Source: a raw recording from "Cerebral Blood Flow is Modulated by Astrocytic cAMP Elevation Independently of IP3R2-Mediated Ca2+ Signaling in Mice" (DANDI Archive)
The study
The authors ask whether a rise in cAMP in mouse cortical astrocytes changes blood vessel diameter, and whether calcium release through the IP3 receptor type 2 (IP3R2) is needed. bPAC, a bacterial enzyme that makes cAMP under blue light, was expressed in astrocytes by AAV. Control mice, IP3R2 knockouts, startle and whisker stimulation serve as comparisons.

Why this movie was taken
It is one of many recordings in the collection, and was not chosen for what it shows. An awake female IP3R2 knockout mouse (15 weeks) with astrocytic bPAC received blue light from 14.2 to 15.2 s. Somatosensory cortex is seen from above with a one-photon macroscope. Albumin-mScarlet labels blood plasma, so surface vessels are bright; neither cAMP nor calcium is shown. Left: fluorescence. Right: smoothed change from the first 14 s (mid-grey none, white brighter, black dimmer; -5% to +5%). Bright lines on both walls mean widening, dark lines narrowing; one bright and one dark wall means movement. Dimming of all vessels during the pulse is light leak. The excerpt runs 0 to 89.4 s, 0.6 s per frame, each averaging three raw frames; small sideways shifts were corrected and broad brightness changes divided out. Scale not recorded.

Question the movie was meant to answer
In a mouse lacking IP3R2, does surface vessel diameter change after the blue-light pulse, and if so where, when and in which direction?

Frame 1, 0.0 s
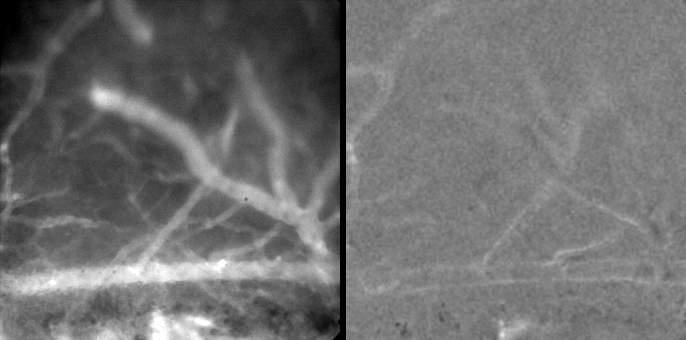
The cortical surface circulation is filmed here from above in an awake mouse: albumin-mScarlet fills the plasma, outlining a broad trunk along the lower part of the field, thick branching vessels converging on one side, and finer branches between them. The thick, smoothly merging vessels are probably veins and some slimmer ones arterioles, but plasma label alone cannot settle this. Pial arterioles set their calibre through smooth muscle tone, which neurons, arousal, endothelium and astrocytes all influence; veins mostly follow passively. Astrocytes wrap parenchymal vessels with endfeet and line the brain surface beneath the pial ones. Blue light will drive bPAC to make cAMP in these unseen cells, testing whether vessels respond when IP3R2, the main route for astrocytic calcium release from stores, is missing.

No light has been given yet, and the vessels are not perfectly at rest. Faint bright edges follow the oblique connecting branch, parts of the lower trunk and several other vessels, while the slim vessel at the far side is slightly brighter along its length. These vessels therefore carry slightly more plasma signal, or are slightly wider, than their pre-pulse average, probably from spontaneous vasomotion or arousal. Edges bright on only one wall may instead reflect small tissue movement.

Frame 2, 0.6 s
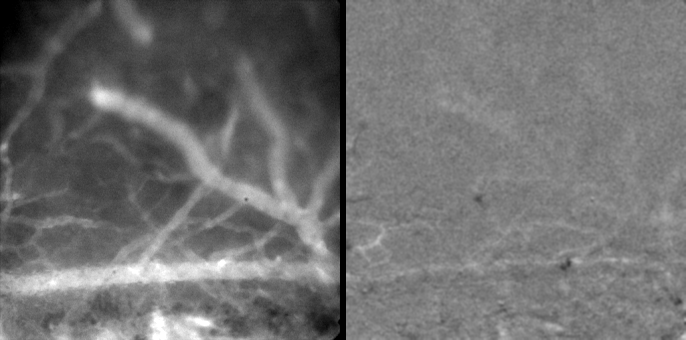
The likely arterioles lose their extra signal together within 0.6 s, too fast for a change in smooth muscle tone. The bright edges along the oblique branch and its continuation, and the extra signal in the slim far vessel, all fall to about baseline, while the thick vein brightens faintly instead. Spontaneous arteriolar vasomotion in mouse cortex typically cycles over about ten seconds, so smooth muscle is unlikely to have relaxed and recovered this quickly. The field as a whole barely moves sideways, and a change shared by slim vessels far apart but not by the vein suits the heartbeat or breathing, sampled too slowly here, at least as well as brain movement. This is a guess.

A network of fine branches beside the trunk now stands out more clearly, and its signal rises along whole slender segments. These vessels have probably moved closer to the focal plane, although a brief change in their plasma content cannot be excluded. The trunk stays bright only along one wall, which suggests local displacement there. This sets the baseline flicker that any response to the light pulse must exceed and outlast.

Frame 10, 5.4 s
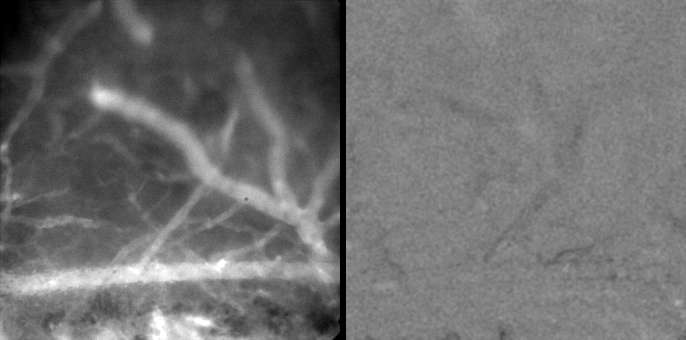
The pial vessels stay close to their resting calibre through these five seconds before the light pulse, but the likely arterioles fluctuate weakly and together. Their bright edges return at 1.8 s along the oblique branch, its continuation past the thick vessel, the short branch and the slim far vessel, then fade. The same vessels turn faintly dark at 3.0 s and again from 4.8 to 5.4 s, when the oblique branch and the short branch show dark lines along their courses. A slow drift toward slightly smaller calibre, from spontaneous smooth muscle tone, is therefore plausible beneath faster flicker. The flicker is shared by separate slim vessels and not by the thick vessel, so pulsation or breathing explains it at least as well as brain movement.

In the fine network beside the trunk, separate short segments brighten and fade within a frame or two while their neighbours stay unchanged. A focus shift should affect the whole network together, so the earlier preference for refocusing now looks weaker. Because red cells exclude labelled albumin, these segments are probably carrying fluctuating mixtures of cells and plasma, a signal that need not involve any diameter change.

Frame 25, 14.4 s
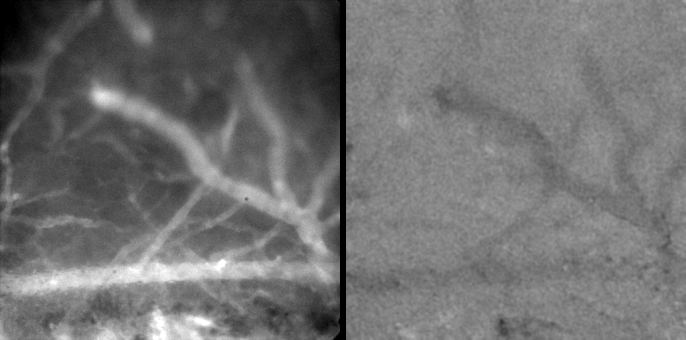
The blue light is now on, so bPAC in the astrocytes should be starting to make cAMP, but the vessels give no sign of a response yet. At 14.4 s the thick converging vessels, and more weakly the trunk and oblique branch, dim across their full width rather than along paired walls. That is the expected light leak, not constriction. The pulse is only a fraction of a second old. In neurons, bPAC's cAMP signal peaks about 1.2 s after light starts (PMC8522238), and a signal from astrocyte to smooth muscle would probably add to that delay.

Until the pulse, the likely arterioles held their resting calibre on average. Their slight darkening lasted to 6.6 s, reversed at 7.2 s, and the oblique branch was faintly bright at 9.6 s before settling close to baseline. The slim far vessel brightened, darkened and brightened again between 7.2 and 9.6 s in step with the oblique branch, which suits pulsation or breathing on top of weak tone changes. A real response must outlast these reversals and the pulse.

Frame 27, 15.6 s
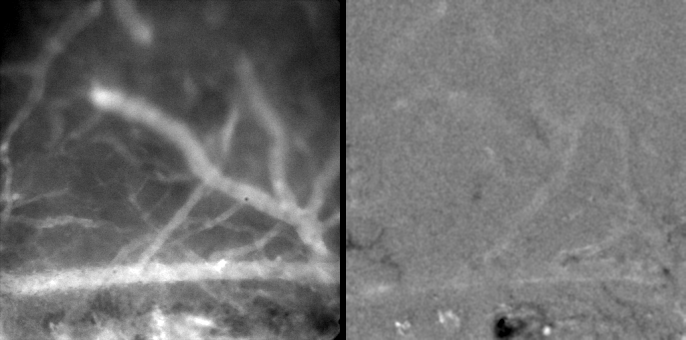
The dimming of the large vessels has gone now that the light is off, confirming that it was light leak rather than constriction. Astrocytic cAMP may still be elevated, but it is not measured here.

The oblique branch is now faintly brighter than baseline along most of its length. The bright line continues across the thick vessel into the slim segment beyond, so these parts are probably one arteriole crossing a vein; the earlier label "connecting branch" may therefore be wrong. A short branch near the trunk and parts of the trunk's edge brighten too. If smooth muscle is starting to relax, this would be the first dilation, about 1.4 s after light onset.

It has appeared in only one frame, though, and resembles the transient brightening at the start. Fine vessels beside the trunk darken at the same moment, and tissue below it changes sharply, so brain movement, perhaps from the mouse reacting to the light, remains equally plausible.

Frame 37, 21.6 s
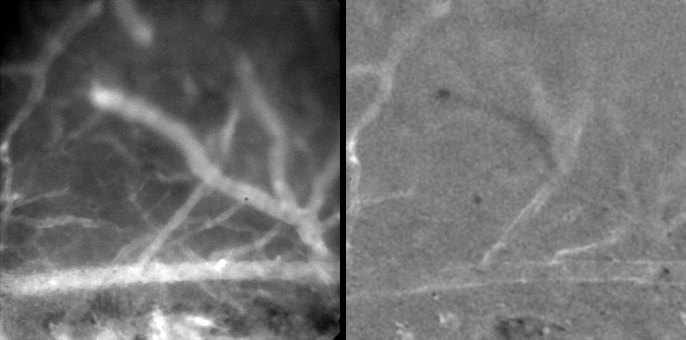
The likely arterioles have dilated, and the widening has now lasted six seconds beyond the pulse. The oblique branch has stayed brighter than baseline in every frame since 15.6 s except 20.4 s, peaking at 18.0 s with two bright walls; averaged up to 20 s it is about 5% wider than before the pulse. Its line continues past the thick vessel into a fork. The short branch and the upper part of the slim far vessel brightened with it, and the lower slim vessel joined from 17.4 s and is strongest at 21.6 s. The trunk widens by only 2 to 3%, along both walls. The thick vessel does not widen and darkens weakly along its upper course, so this is not a general rise in plasma signal, and the contrast supports its being a vein.

The signal nearly vanishes at 20.4 s and is back by 21.6 s. Smooth muscle is unlikely to contract and relax that fast. A similar flicker was shared by these vessels before the pulse, so pulsation, breathing or movement probably rides on a steadier dilation.

Such a dilation would not require IP3R2-dependent calcium release. Astrocytic cAMP could drive it, but so could arousal or the light itself: in mice without any opsin, blue light relaxes arteriolar smooth muscle directly and leaves veins unchanged (PMC5290324).

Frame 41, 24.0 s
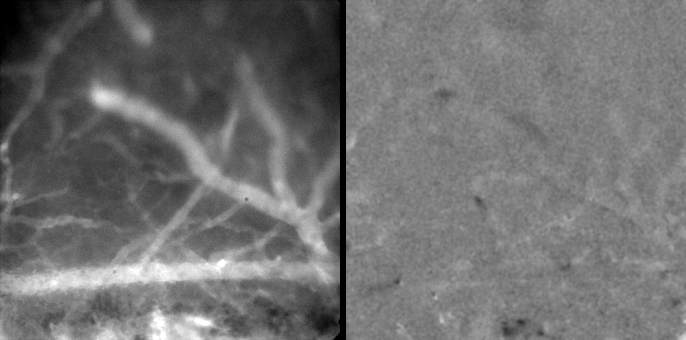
The likely arterioles stay dilated until 23.4 s, then lose most of their signal within one frame at 24.0 s. The oblique branch keeps about the same brightness from 22.2 to 23.4 s, and the lower slim far vessel remains among its brightest of the recording so far. At 24.0 s the oblique branch, the short branch and the upper slim vessel drop to baseline together, while the lower slim vessel keeps roughly half its signal. A loss this abrupt resembles the dip at 20.4 s, which reversed within two frames, so it does not yet show that smooth muscle has regained tone.

The thick vessel brightens briefly along one wall at 22.2 s, which suggests displacement. Its upper course stays faintly dark until the arterioles dip at 24.0 s, when the darkening lifts.

In neurons, the cAMP signal after a brief bPAC flash decays with a half-time of about 10 s (PMC8522238), so astrocytic cAMP could still be raised here. A widening held for eight seconds is compatible with that, with arousal, or with a direct effect of the light on smooth muscle.

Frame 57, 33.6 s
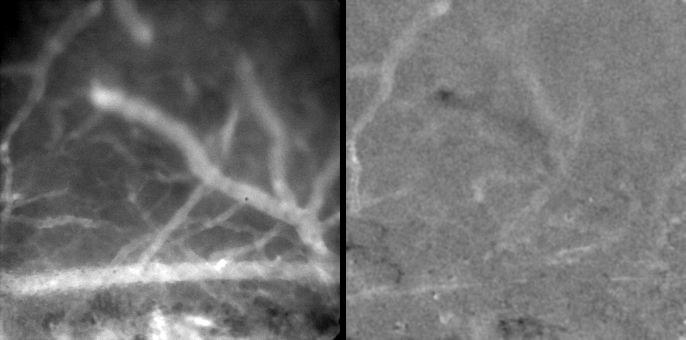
The likely arterioles recover from the dip within a frame or two and remain wider than before the pulse for most of this interval, so the earlier dilation has continued rather than ended. From 24.6 to 30.0 s the slim far vessel stays bright along its length, and the oblique branch, with its fork past the thick vein, stays faintly bright in nearly every frame. The level sinks slowly, with the oblique branch touching baseline only briefly at 30.6 and 32.4 s, then climbs again by 33.6 s, when the lower slim vessel shows two bright walls. The vein stays weakly dark along its upper course, so plasma signal has not simply risen everywhere.

The rapid dips occur together in slim vessels far apart and are absent or reversed in the vein, which suits pulsation or breathing better than separate contractions. Fine vessels beside the trunk darken at 31.8 to 33.6 s, while the trunk brightens mainly along one wall, so local movement probably contributes there.

The renewed rise comes about 19 s after light onset. Its waxing suits vasomotion or arousal on top of a lasting, weak dilation. Astrocytic cAMP, arousal or the light itself could underlie that raised level, and the signal cannot separate them.

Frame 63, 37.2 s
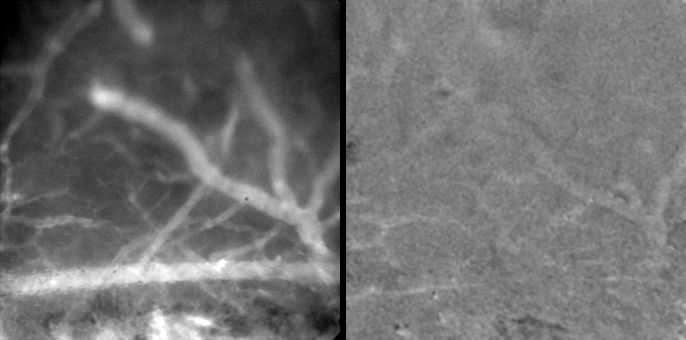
The likely arterioles reach a strong peak at 34.2 s and then wane, with brief dips along the way. At the peak the oblique branch shows two bright walls and the slim far vessel is bright along its length, while the trunk brightens along both walls only in the half nearer the converging veins. This supports smooth muscle relaxation. The signal weakens at 35.4 s, returns clearly at 36.0 s and drops again at 37.2 s, when the oblique branch is at baseline but the upper slim vessel still keeps part of its signal. Muscle tone is unlikely to reverse that fast, so pulsation, breathing or movement probably cuts into a slower decline.

Because the slim vessel has not returned fully to its pre-pulse level, a lasting weak dilation remains possible under this waxing and waning, whether driven by arousal, vasomotion, the light itself or an IP3R2-independent signal.

The thick vein's dark upper course clears abruptly after 34.2 s, while the veins near the confluence, faintly brighter than baseline since about 22 s, brighten briefly further. Passive filling after arteriolar dilation is possible, but fine vessels beside the trunk brighten too, so a focus or plasma change could explain both.

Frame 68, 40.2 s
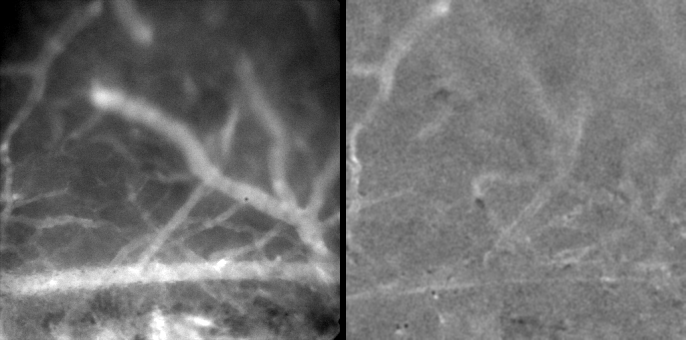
The likely arterioles widen again, about 24 s after light onset. The upper slim far vessel, never fully back at its pre-pulse level, strengthens from 38.4 s with its side branch and holds through four frames to its highest so far at 40.2 s, with paired bright walls along the lower stretch. This steady build-up fits relaxing smooth muscle better than movement. The oblique branch follows more weakly: it is modestly bright from 38.4 to 39.6 s, then clearly brighter at 40.2 s, continuing across the thick vein into two branches. The vein does not widen with them, and the faint brightening near the venous confluence weakens, giving little support for passive filling.

The loss at 37.2 s lasted only about a second, so this and the rise at 34.2 s are probably swings about a raised level rather than separate dilations from rest. A lasting IP3R2-independent effect is therefore still open, as are arousal, vasomotion and a direct effect of the light.

A hooked fine vessel brightens beside a dark spot, probably from shifting plasma and red cells or displacement.

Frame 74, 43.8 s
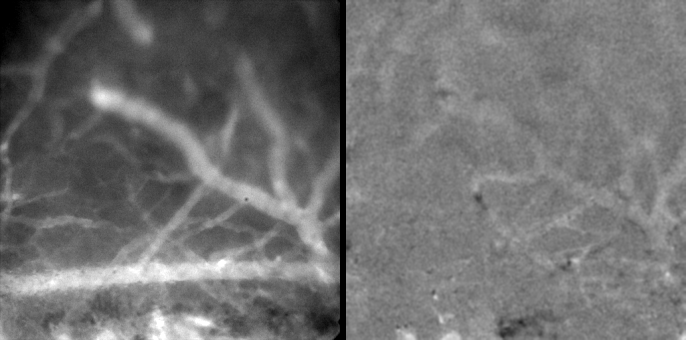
The likely arterioles pass the peak of this widening and sink toward their pre-pulse calibre without staying there. The oblique branch peaks at 40.8 s, with two bright walls continuing across the thick vein, while the slim far vessel and one wall of the trunk stay bright. All weaken from 41.4 s and are faint at 42.0 to 42.6 s, then brighten clearly together at 43.2 s and weaken again by 43.8 s, when the slim vessel still keeps part of its signal.

Such synchrony in widely separated vessels, with paired walls, fits movement poorly. Arterial pulsation or breathing, sampled too slowly at this frame rate, could add fast apparent cycles to slower changes in muscle tone, though this is a guess. The average over several seconds therefore tells more about tone than any single frame, and that average has stayed above baseline since the pulse. A lasting weak dilation, with or without astrocytic cAMP, is thus compatible with the record so far.

Veins near the confluence brighten faintly as the arterioles fade and again at 43.8 s, alongside some fine vessels. This opposite flicker could reflect filling or changing plasma content.

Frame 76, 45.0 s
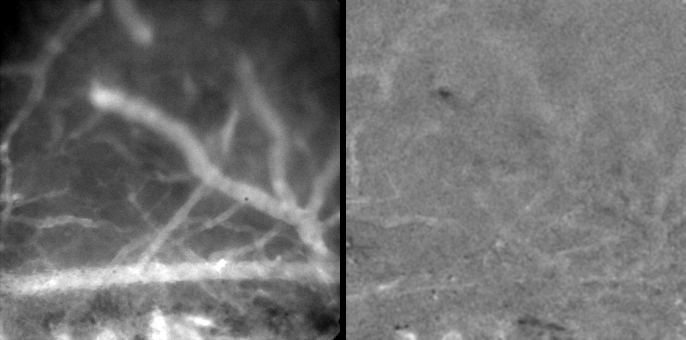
The likely arterioles are in the trough of a cycle about 31 s after light onset, with only a partial return of signal. By 45.0 s the slim far vessel and its side branch are faintly brighter, as are the short branch near the trunk and a stretch of the trunk's edge. The oblique branch joins them only weakly, so this is not yet another peak. The slim vessel remains above its pre-pulse level even here, so smooth muscle has not clearly regained its full resting tone.

The thick vein behaves differently: at 44.4 s its lower course toward the confluence brightens faintly across its width, while the arterioles are quiet, and it fades as they recover. Without paired bright walls, this suggests changing plasma content or focus more than widening, which weakens passive filling as an explanation. The hooked fine vessel and fine branches near the trunk fade from 43.8 s, also without sustained change.

The vein's blunt end, where it probably rises from the cortex, darkens. A local shift in depth or plasma content could cause this.

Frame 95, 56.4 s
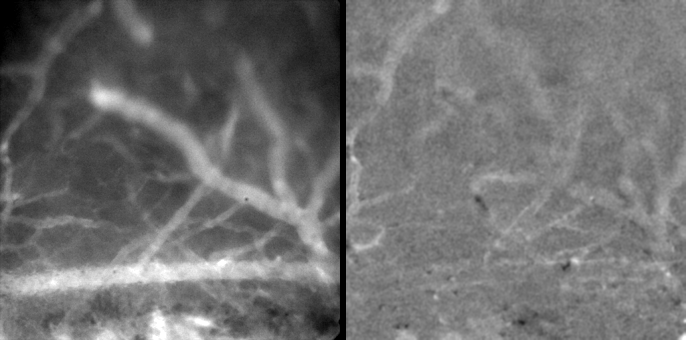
The likely arterioles widen twice more, with a brief low point between, so their tone keeps cycling around a level above the pre-pulse one. They are weak at 46.8 to 47.4 s; by 48.6 s the slim far vessel shows two bright walls and the oblique branch brightens with it, peaking at 49.2 s. The oblique branch touches baseline at 51.0 s. Both vessels then recover unevenly from 52.2 s, with quick dips, and reach a new peak at 55.8 s, about 42 s after light onset, again with paired walls and still strong at 56.4 s.

The clearest peaks since 34 s come roughly 6 to 9 s apart, in the range of typical vasomotion. That rhythm suggests smooth muscle cycling, but it does not explain why the average has stayed raised since the pulse. Astrocytic cAMP, arousal or the light itself could have shifted that level.

Veins near the confluence are faintly bright at 46.8 and 52.8 to 56.4 s, whether the arterioles are quiet or wide, so passive filling remains unproven. The hooked fine vessel brightens again beside a dark segment at 56.4 s, probably from redistributed plasma and red cells.

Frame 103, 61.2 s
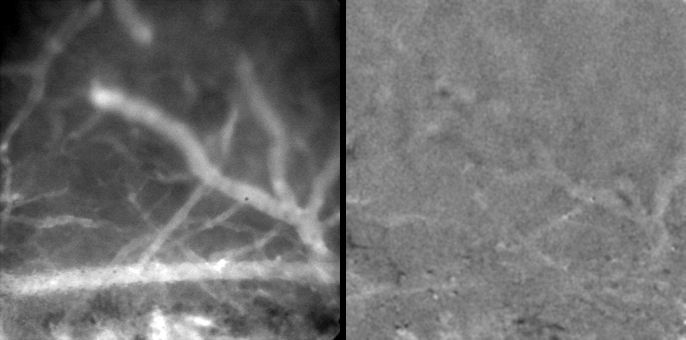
The likely arterioles hold their widening through 58.8 s, then regain tone and reach their pre-pulse calibre by 61.2 s, about 47 s after light onset. The slim far vessel keeps two bright walls through 58.8 s, while the oblique branch stays bright and its signal continues past the thick vein into a fork. The trunk brightens along both walls toward the confluence. All fade from 59.4 s, and by 61.2 s the oblique branch is slightly below baseline. With its start at about 55 s, this plateau lasts over 3 s, and its shared, graded decline fits smooth muscle rather than pulsation.

Unlike the earlier dips of a frame or two, this loss builds over several frames. The raised level that followed the pulse may therefore be ending, on a time scale that does not by itself distinguish fading astrocytic cAMP from a change in arousal.

Veins near the confluence stay faintly bright at 61.2 s after the arterioles have faded. Delayed passive filling is possible, but without clear paired walls, plasma content or focus could explain it.

The hooked fine vessel and the dark segment revert by 57.0 s, while the arterioles stay wide, so those brief signals are probably plasma and red cell redistribution rather than dilation.

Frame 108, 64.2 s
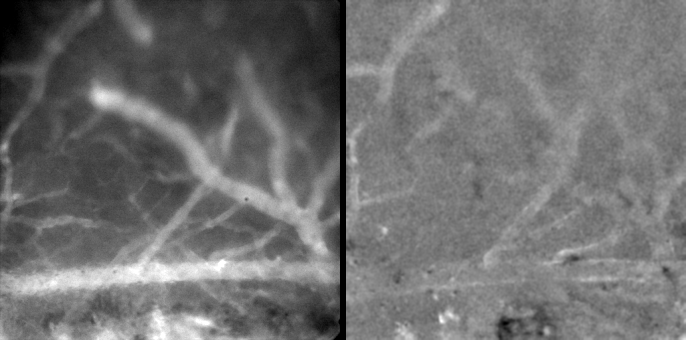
The likely arterioles rest for about two seconds, then appear to widen again together at 64.2 s, 50 s after light onset. The slim far vessel's upper part brightens faintly at 63.6 s. One frame later it brightens along its length with its side branch, as do the oblique branch, its fork beyond the thick vein and the short branch near the trunk. The trunk brightens along both walls toward the confluence, while the thick vein does not widen. Such spread fits a shared relaxation of smooth muscle, though the jump is mostly one frame old and may be sharpened by movement.

This comes 6 to 8 s after the last plateau, continuing the vasomotion-like rhythm. Tissue below the trunk shifts abruptly at 63.0 s and stays shifted, about a second before the widening. The mouse may have moved, so arousal could have triggered this cycle, but behaviour is not shown.

Veins near the confluence stay faintly bright even while the arterioles are quiet, which further weakens passive filling.

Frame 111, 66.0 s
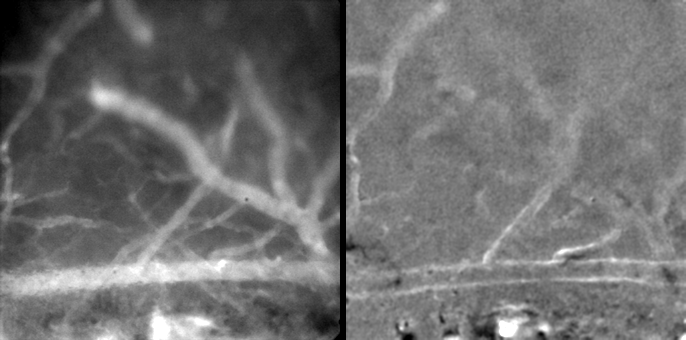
The latest widening is real and still building, about 52 s after light onset. It holds through four frames, so my caution about a jump seen in a single frame is mostly answered. The oblique branch gains two sharper bright walls, and the slim far vessel stays bright. The trunk changes most: both walls brighten, first toward the confluence and then along nearly its whole visible length, which brain movement alone would not produce.

If the trunk is an artery feeding the oblique branch, smooth muscle is probably relaxing along connected vessels. A large vein or sinus widening passively would look similar, and the plasma label cannot tell them apart. The short branch brightens on the wall away from the trunk and darkens on the near side at its bend, so it has also shifted, perhaps pushed by the widening trunk.

Tissue below the trunk keeps changing abruptly, so a movement- or arousal-linked dilation remains as plausible as vasomotion. This late timing gives little support for a direct cAMP response.

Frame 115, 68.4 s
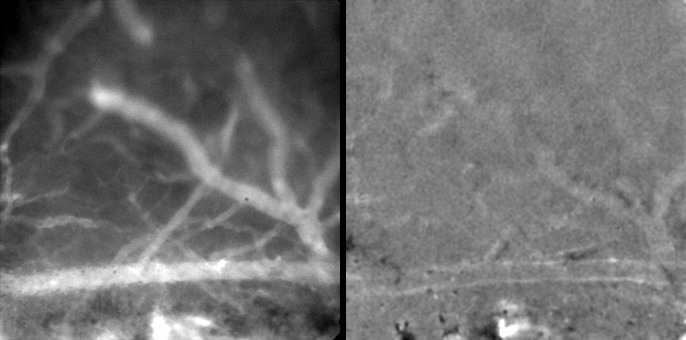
The likely arterioles regain tone and are close to rest by 68.4 s, about 54 s after light onset, so this widening was a passing event. The oblique branch and its continuation past the thick vein fade to baseline. The slim far vessel dips at 66.6 s, partly recovers at 67.2 s and weakens by 68.4 s, while its lower part still keeps some signal. The overall decline fits smooth muscle contracting, with pulsation, breathing or movement adding the brief dip.

The trunk loses its widening more slowly, keeping two bright walls at about half their peak strength, clearest toward the confluence. It peaked together with the slim vessels to within a second, and its walls share their quick flicker, so a larger artery that recovers later is likelier than a passively filled vein or sinus, though the plasma label cannot settle this.

The short branch loses its bright wall but keeps a dark side, and the oblique branch's base has a similar dark side, suggesting leftover displacement or slight narrowing. The thick vein's lower course stays faintly bright across its width as the arterioles fade, so plasma content or focus remains as plausible as delayed filling.

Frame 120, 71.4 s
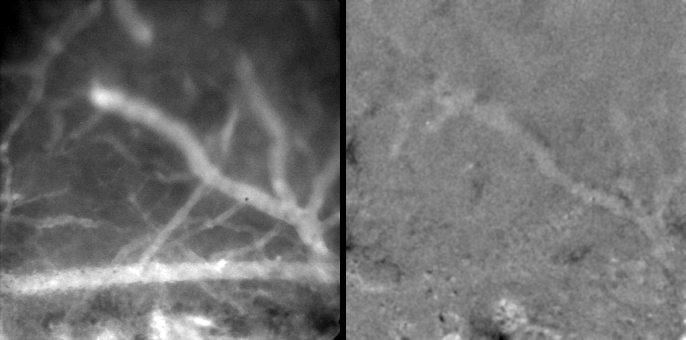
The likely arterioles stay near rest about 57 s after light onset, while the thick vein now carries more plasma signal. The trunk's paired bright walls fade from 69.6 s and are gone by 71.4 s, so its widening has also reversed, a few seconds after the slim vessels. The slim far vessel's lower stretch darkens at 70.8 to 71.4 s, which could be slight narrowing beyond rest or a small displacement.

The vein brightens stepwise from 70.2 s across its full width, from its blunt end and the tributaries there down to the confluence. Its upper course had darkened during earlier arteriolar widenings, so this is a reversal. One-photon light sums signal through depth, so a vein swelling in depth could brighten without paired walls; my earlier notes relied too heavily on their absence. Delayed filling about 5 s after the arteriolar peak is thus plausible, but lower red cell content or refocusing could look the same. The trunk does not share this brightening, which modestly favours its being an artery.

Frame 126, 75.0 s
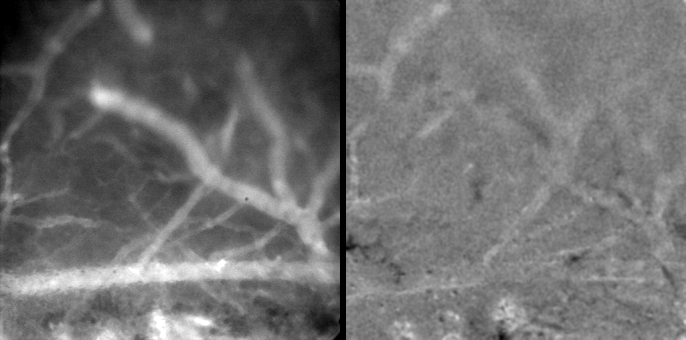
The likely arterioles start another widening about 58 s after light onset, this time from rest. The slim far vessel and its side branch brighten at 72.6 s, waver, then strengthen with paired walls at 75.0 s. The oblique branch rises faintly at the same time and is clearly brighter at 75.0 s, along with its fork beyond the thick vein. The trunk's outer edge brightens with them at 72.6 s, so the trunk does not lag here, which modestly favours its being an artery. This extends the irregular cycling of smooth muscle tone. A fresh rise so long after the pulse is more readily explained by vasomotion or arousal than by cAMP made during that one second.

In a small curved tributary at the thick vein's blunt end, a bright patch appears in the lower limb at 71.4 to 72.0 s, moves round the bend at 72.6 to 73.2 s and spreads toward the vein by 73.8 s. It is probably a slow pocket of plasma-rich blood draining inward, which supports the vein's identity. The vein's own brightening fades within a second or two and its upper course weakens again, so changing plasma content now looks likelier than delayed filling.

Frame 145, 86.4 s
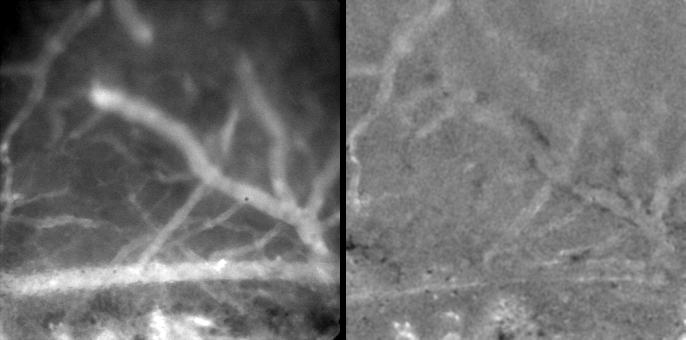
The likely arterioles complete the widening under way at 75.0 s, wane slowly and then widen again, strongest at 85.8 s and still wide at 86.4 s, about 72 s after light onset. After peaking at about 75.6 s the slim far vessel fades first, being weak at 78.6 to 79.2 s, while the oblique branch keeps two bright walls at 76.8 s. Both recover in part at 79.8 to 81.6 s. They are weak at 82.8 to 84.6 s, although the upper slim vessel stays above its pre-pulse level, then brighten together, with the trunk along both edges. The main peaks lie about 10 s apart, longer than the 6 to 9 s seen earlier, so smooth muscle tone is probably cycling irregularly rather than by a fixed rhythm.

The thick vein and tributaries at its blunt end brighten as the arterioles wane. By 82.8 s parts of the vein show a bright core beside dark walls, so it is not widening; slight narrowing, displacement or sharper focus fits better. At 82.8 to 84.6 s a second bright patch moves round the bend of the curved tributary toward the vein, as at 71.4 to 73.8 s. Plasma-rich blood thus seems to drain along it repeatedly, while the arterioles are weak.

